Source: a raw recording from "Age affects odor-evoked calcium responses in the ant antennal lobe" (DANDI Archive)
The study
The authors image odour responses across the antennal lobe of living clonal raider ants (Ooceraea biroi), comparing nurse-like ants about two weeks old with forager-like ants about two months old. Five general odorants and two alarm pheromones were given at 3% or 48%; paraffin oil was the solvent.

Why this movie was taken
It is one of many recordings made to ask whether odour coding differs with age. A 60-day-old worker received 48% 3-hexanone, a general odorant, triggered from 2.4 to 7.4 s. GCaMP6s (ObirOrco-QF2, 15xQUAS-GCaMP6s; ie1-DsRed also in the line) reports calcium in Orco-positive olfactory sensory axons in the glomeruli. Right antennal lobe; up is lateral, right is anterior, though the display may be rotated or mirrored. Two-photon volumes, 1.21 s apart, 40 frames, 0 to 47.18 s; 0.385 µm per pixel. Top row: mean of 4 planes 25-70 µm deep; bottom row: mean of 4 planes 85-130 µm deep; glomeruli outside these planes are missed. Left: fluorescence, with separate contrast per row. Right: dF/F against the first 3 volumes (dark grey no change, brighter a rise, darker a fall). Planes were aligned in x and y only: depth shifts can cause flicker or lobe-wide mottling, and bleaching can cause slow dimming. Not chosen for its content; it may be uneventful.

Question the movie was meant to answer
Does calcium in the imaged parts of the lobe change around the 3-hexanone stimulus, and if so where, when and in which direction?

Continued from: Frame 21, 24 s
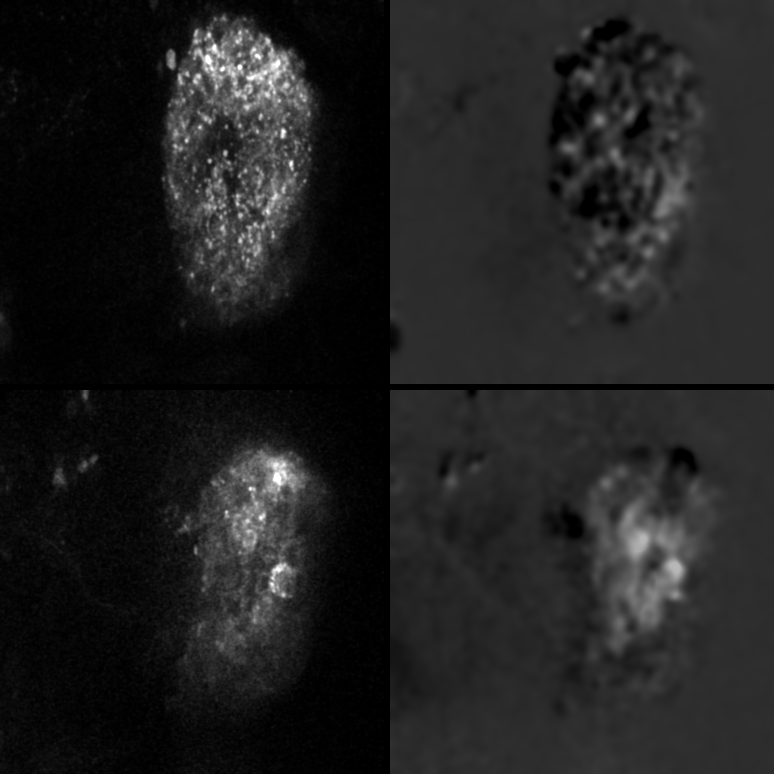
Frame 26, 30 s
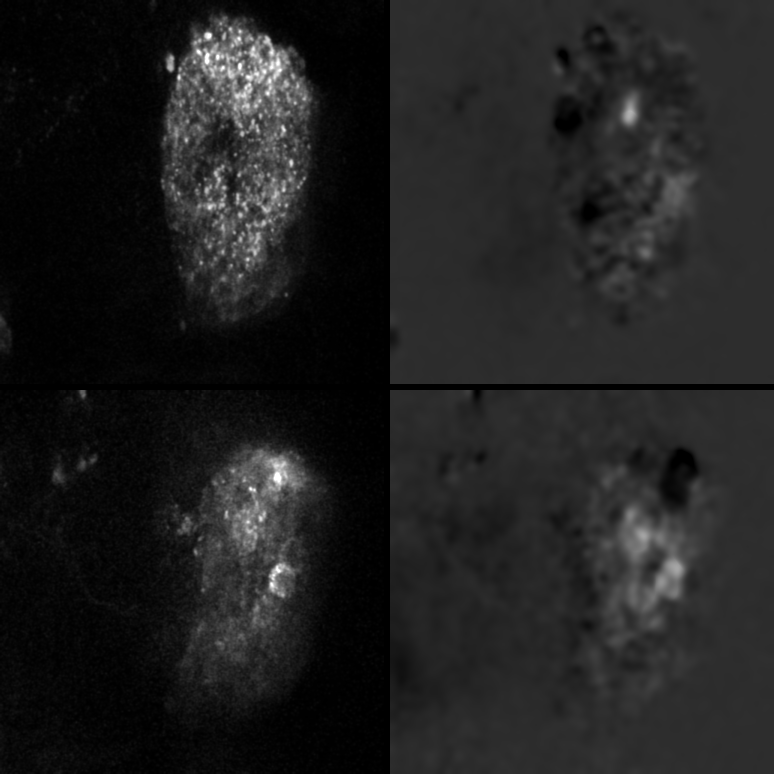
The brain is at rest again, so the slow aftermath of the odour response can be read more directly. Realignment finishes by about 27 s, when the shallow speckle gives way to near-baseline signal, and no large displacement follows.

Deep axons are losing calcium gradually: the medial foci thin and the central focus dims, yet central signal remains about 40% raised almost 23 s after the trigger ended. The rounded anterior glomerulus keeps its bright rim and still exceeds the central focus. Its punctate ring looks much as it did during the odour response, so slower decay is likelier than a changed section, though one could contribute. The shallow anterior patch fades modestly, while the compact focus hardly declines from 27 s, consistent with sustained receptor firing or a lasting depth offset.

The rounded posterior-lateral and centro-medial dark patches persist in stillness, favouring locally reduced calcium. I blamed the deep lateral-anterior dark spot on incomplete return at 24 s, but it lies on the bright resting cluster, whose signal has slid from about 15% above baseline at 5-8 s to about 20% below, in quiet volumes too. A slow loss of resting calcium, perhaps with some bleaching, fits better than displacement.

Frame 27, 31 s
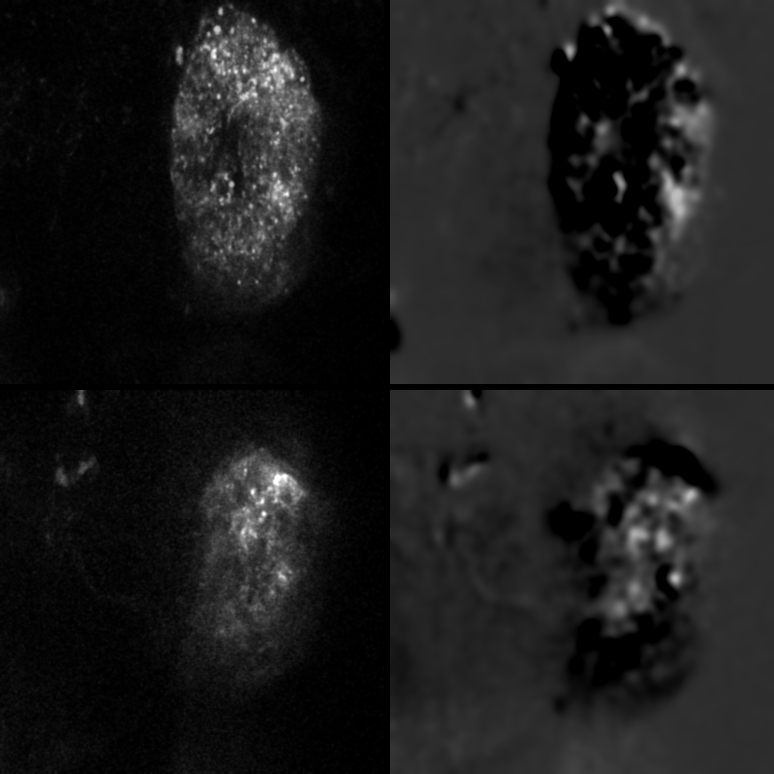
The brain has been displaced again after several quiet seconds, so the sudden shallow darkening is neither inhibition nor the end of the odour response. The shallow lobe and the small body beside it shift laterally and anteriorly, and the small ringed profile medial to the dark centre returns, as at 23 s. The brain thus seems to move repeatedly to nearly the same second position, which fits intermittent muscle contraction or internal pumping better than progressive drift. The shallow compact focus disappears and the anterior patch surges, but neither can be read as calcium.

The deep lobe loses signal at its medial end, and the rounded anterior glomerulus breaks into puncta as its section changes. Central deep axons still exceed baseline, probably from lingering calcium, though their brightness is not comparable with 30 s. The lateral-anterior dark spot merges into the band seen during earlier displacements, as expected when the bright cluster there moves out of the section, so this volume says nothing about its calcium.

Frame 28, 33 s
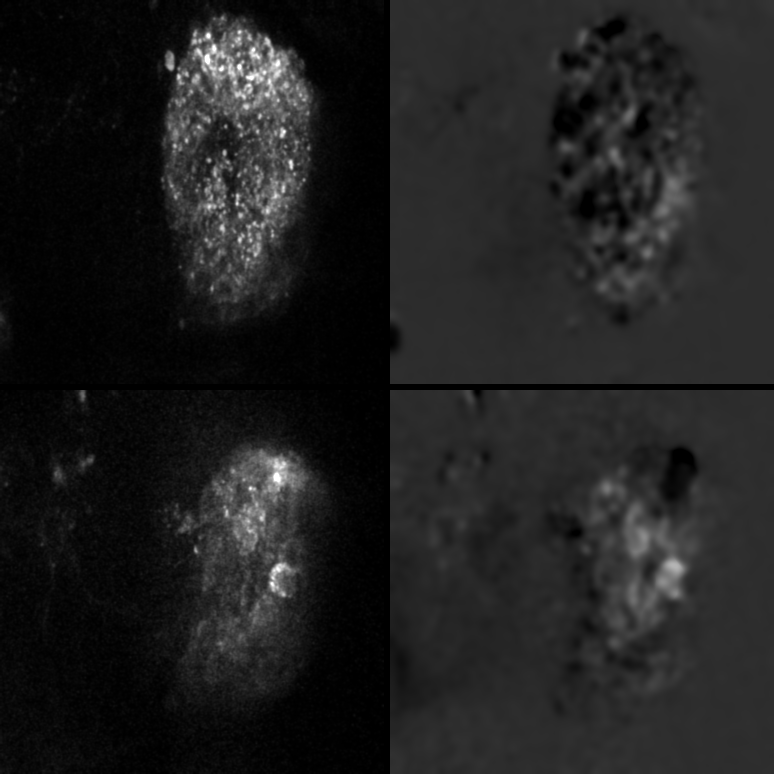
The brain has sprung most of the way back within one volume, so the recovery in both depths is tissue realigning rather than axons regaining calcium. In the shallow lobe, the small ringed profile disappears, dense puncta return and the anterior patch drops from its surge to a modest rise. Fine light-dark mottling shows that realignment is incomplete, so neither the darkening that remains nor the compact focus, now hard to separate from the speckle, can be interpreted here.

In the deep lobe, the medial losses largely fade and the rounded anterior glomerulus regains its bright, incomplete rim, still the strongest rise. The central focus is weaker but still above baseline, with a diffuse streak medial to it, so odour-evoked calcium probably lingers about 25 s after the trigger ended. The anterior glomerulus may decay more slowly, or its axon-rich rind may be better in focus than at baseline. The lateral-anterior dark band again shrinks to a spot over the bright cluster, about as dim as at 30 s, so the cluster's slow loss of signal continues from where the displacement interrupted it.

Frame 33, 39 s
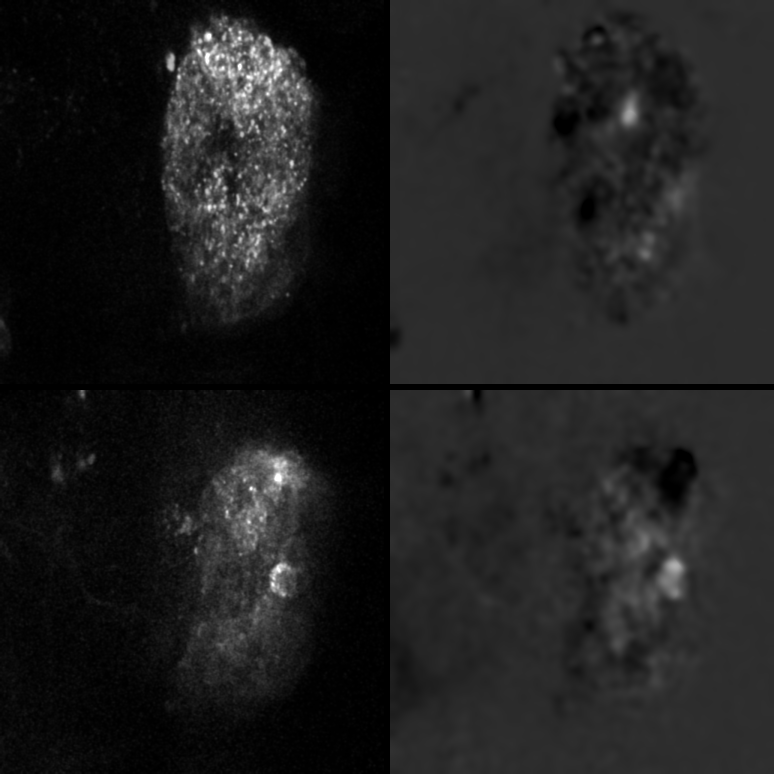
The brain has settled again, and the odour-evoked calcium is subsiding at different rates across glomeruli. From 34 s no large displacement follows, though slight speckle at 36-38 s suggests small movements. Deep axons around the central focus and the medial streak dim towards baseline, leaving a faint rise about 31 s after the trigger ended. The shallow anterior patch shrinks over the same seconds, as expected for calcium clearance after a real sensory response, although bleaching could add to the decline.

The shallow compact focus returned as soon as the tissue settled and has faded far less than the deep focus beneath it. That further weakens the possibility that active deep tissue drifted into the shallow planes. Sustained receptor firing, or an offset of brightly labelled axons, fits better. The rounded anterior glomerulus likewise stays about 50% above baseline, with the same ambiguity. The two shallow dark patches also persist, consistent with local suppression or a lasting offset, and slow recovery is not yet evident.

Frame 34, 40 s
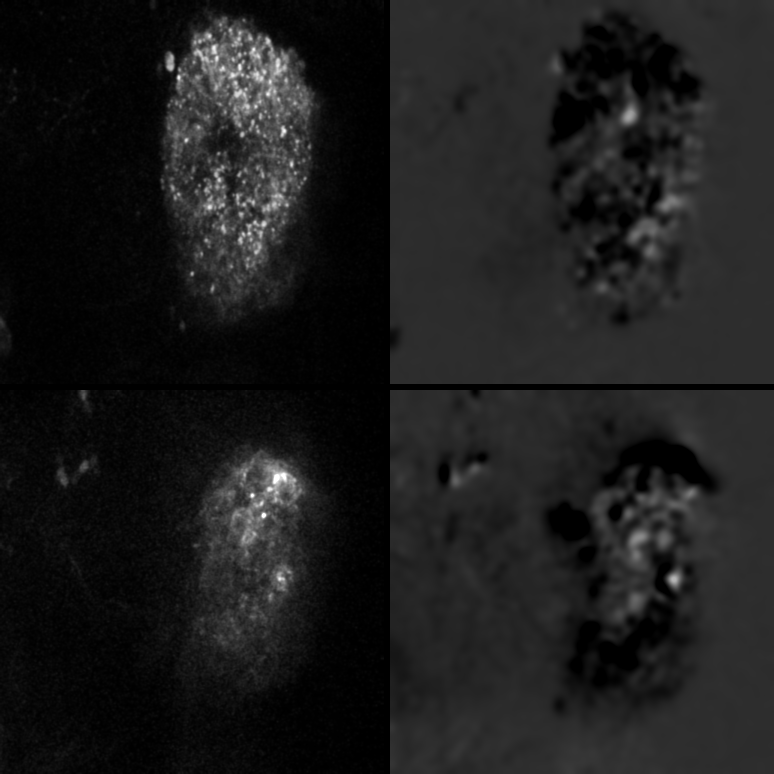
The brain has been displaced again after about six quiet seconds, so the sudden darkening in both depths is neither inhibition nor the end of the fading odour response. The deep section loses signal along its lateral-anterior edge and medial end, and the rounded anterior glomerulus breaks from a ring into a few puncta. A labelled patch just posterior to the lobe drops out of view, as expected if the planes now cut a different depth.

The shallow lobe is only partly affected: its axons darken in a coarse speckle, but its outline hardly shifts and the compact focus survives, smaller, instead of vanishing as at 31 s. The movement was therefore probably weaker there, or still under way during this scan, again fitting intermittent muscle contraction or internal pumping.

Central deep axons look brighter in granular spots than at 39 s, but this coincides with the new section, so it is not evidence of renewed calcium entry. The two shallow dark patches merge into the wider loss and cannot be judged here.

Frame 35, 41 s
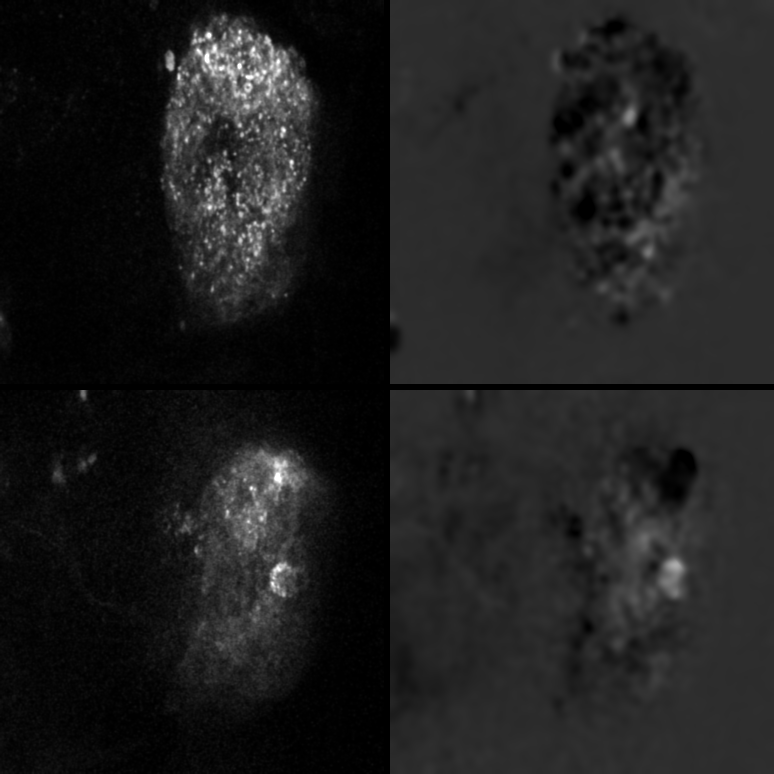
The brain is springing back from the displacement at 40 s, so the recovery is tissue realigning rather than axons regaining calcium. In the deep lobe, the medial losses largely fade, the labelled patch just posterior to the lobe reappears, and the lateral-anterior dark band shrinks to a spot, as after earlier displacements. The granular central spots give way to a faint diffuse rise, confirming that they came from a different section. That remaining rise probably reflects the last odour-evoked calcium, almost 34 s after the trigger ended.

The rounded anterior glomerulus is again a ring of labelled axons, but its rise now fills much of the profile, suggesting a slightly different depth rather than new receptor input.

Shallow axons lag: their darkening softens but stays widespread, and the compact focus survives, fainter. If shallow planes are scanned first, as the 16-17 s sequence suggested, they may have been sampled before the return was complete. Neither suppression nor decay can be judged there yet.

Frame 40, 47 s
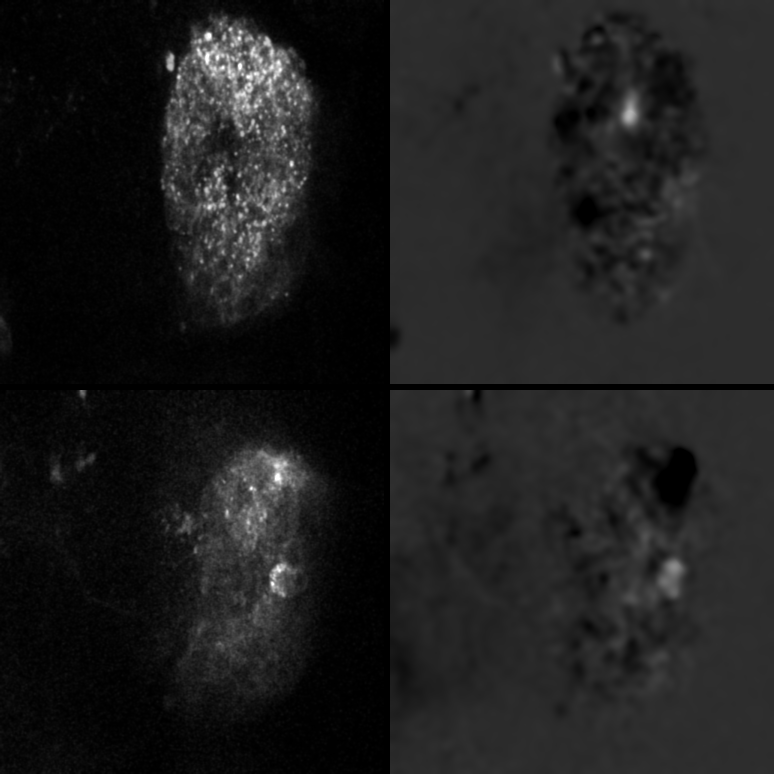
The brain settles back by about 42 s, with no further large displacement, and the odour-evoked calcium is nearly gone from most axons. Around the central focus and medial streak, deep axons dim from a diffuse rise to a faint trace almost 40 s after the trigger ended, while the shallow anterior patch shrinks almost to baseline. This parallel decline fits calcium clearance after real sensory input, though bleaching may contribute and probably helps leave much of both depths slightly below baseline.

The rounded anterior glomerulus is still about 37% above baseline, roughly half its peak. It rose with the odour and has kept its punctate ring while fading slowly, so prolonged calcium, from continued firing or slow clearance, is likelier than a lasting tissue offset. The shallow compact focus recovers at 42 s and stays strong; it began only after the trigger ended, so late recruitment, spontaneous firing and a small depth offset all remain open. The two shallow dark patches show no recovery, so their link to the odour rests on their timing alone. The bright lateral-anterior cluster is still losing signal, and marks beside structures posterior to the lobe betray an imperfect return.

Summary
In the antennal lobe, Orco-positive sensory axons carry receptor signals into glomeruli, and GCaMP6s reports calcium in those axons. They were near rest until about 4 s. Deep axons then began gaining calcium at 5 s, rose broadly by 6 s, and resolved by 7-10 s into central, anterior and medial foci of unequal strength, the strongest reaching about twice their resting fluorescence. Shallow axons showed a weaker anterior and medial rise. The deep response passed its peak by 15 s and faded unevenly, leaving a central trace at 47 s; the rounded anterior glomerulus rose with the others but lost only half of its rise. Residual odour, continued firing and slow calcium clearance could each prolong it.

The brain shifted briefly at 16-17, 19, 23, 31 and 40 s, probably through muscle contraction or internal pumping. The accompanying lobe-wide losses largely reversed and were not inhibition. A shallow compact focus that appeared at 11 s, after the trigger ended, and two shallow dark patches outlasted the main response.

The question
Yes for rises. Calcium increases after the 3-hexanone trigger, most convincingly in the deep central, anterior and medial axons. The rise is broad by 6 s, is sharpest at 7-10 s before any large movement, and fades over tens of seconds. The quiet volumes at 18, 22, 30, 39 and 47 s show this decay. The shallow anterior patch gives a smaller, similar response. A second 3-hexanone recording from this ant shows a closely matching deep pattern with the same onset, whereas its ethylpyrazine recording leaves the deep centre nearly flat at that time, so the pattern depends on the odour.

Decreases are plausible but unproven. The two shallow patches dim by about 15% at 7-10 s while their puncta stay in place and the lobe does not bleach, which favours suppression over displacement. Darkening in the same region also occurs in this ant's other two recordings, including ethylpyrazine, so it may not be specific to 3-hexanone, and here it never recovers. No paraffin-oil trial was compared, and one ant cannot address age. Averaged planes prevent counting or identifying glomeruli.

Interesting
1. Deep foci differ in growth and decay: the small medial group levels off by about 8 s and fades early, the central focus outlasts its neighbours, and the rounded anterior glomerulus overtakes it from 24 s. Receptor types may differ in affinity or adaptation. I am moderately confident of the differences, less of their cause. Repeated trials with motion correction in depth, several doses and measured odour concentration would test this.

2. The brain repeatedly moves to a similar second position and springs back. I am confident of the movement, but its source is a guess. Filming the mouthparts, antennae and heart during imaging, including solvent trials, could reveal whether muscle or pumping drives it and whether odour changes its rate.

3. The bright lateral-anterior cluster rises only about 15% and then slides to about 25% below baseline by 47 s, more than the lobe as a whole dims. In the same ant's ethylpyrazine recording, the matching corner is about three times dimmer at rest and brightens about fourfold. The high resting signal here may therefore be tonic or leftover calcium in ethylpyrazine-sensitive axons, slowly running down. I am fairly confident of the different tuning, less of the leftover calcium. Knowing the trial order, and adding a calcium-independent label in the same axons, would test it.

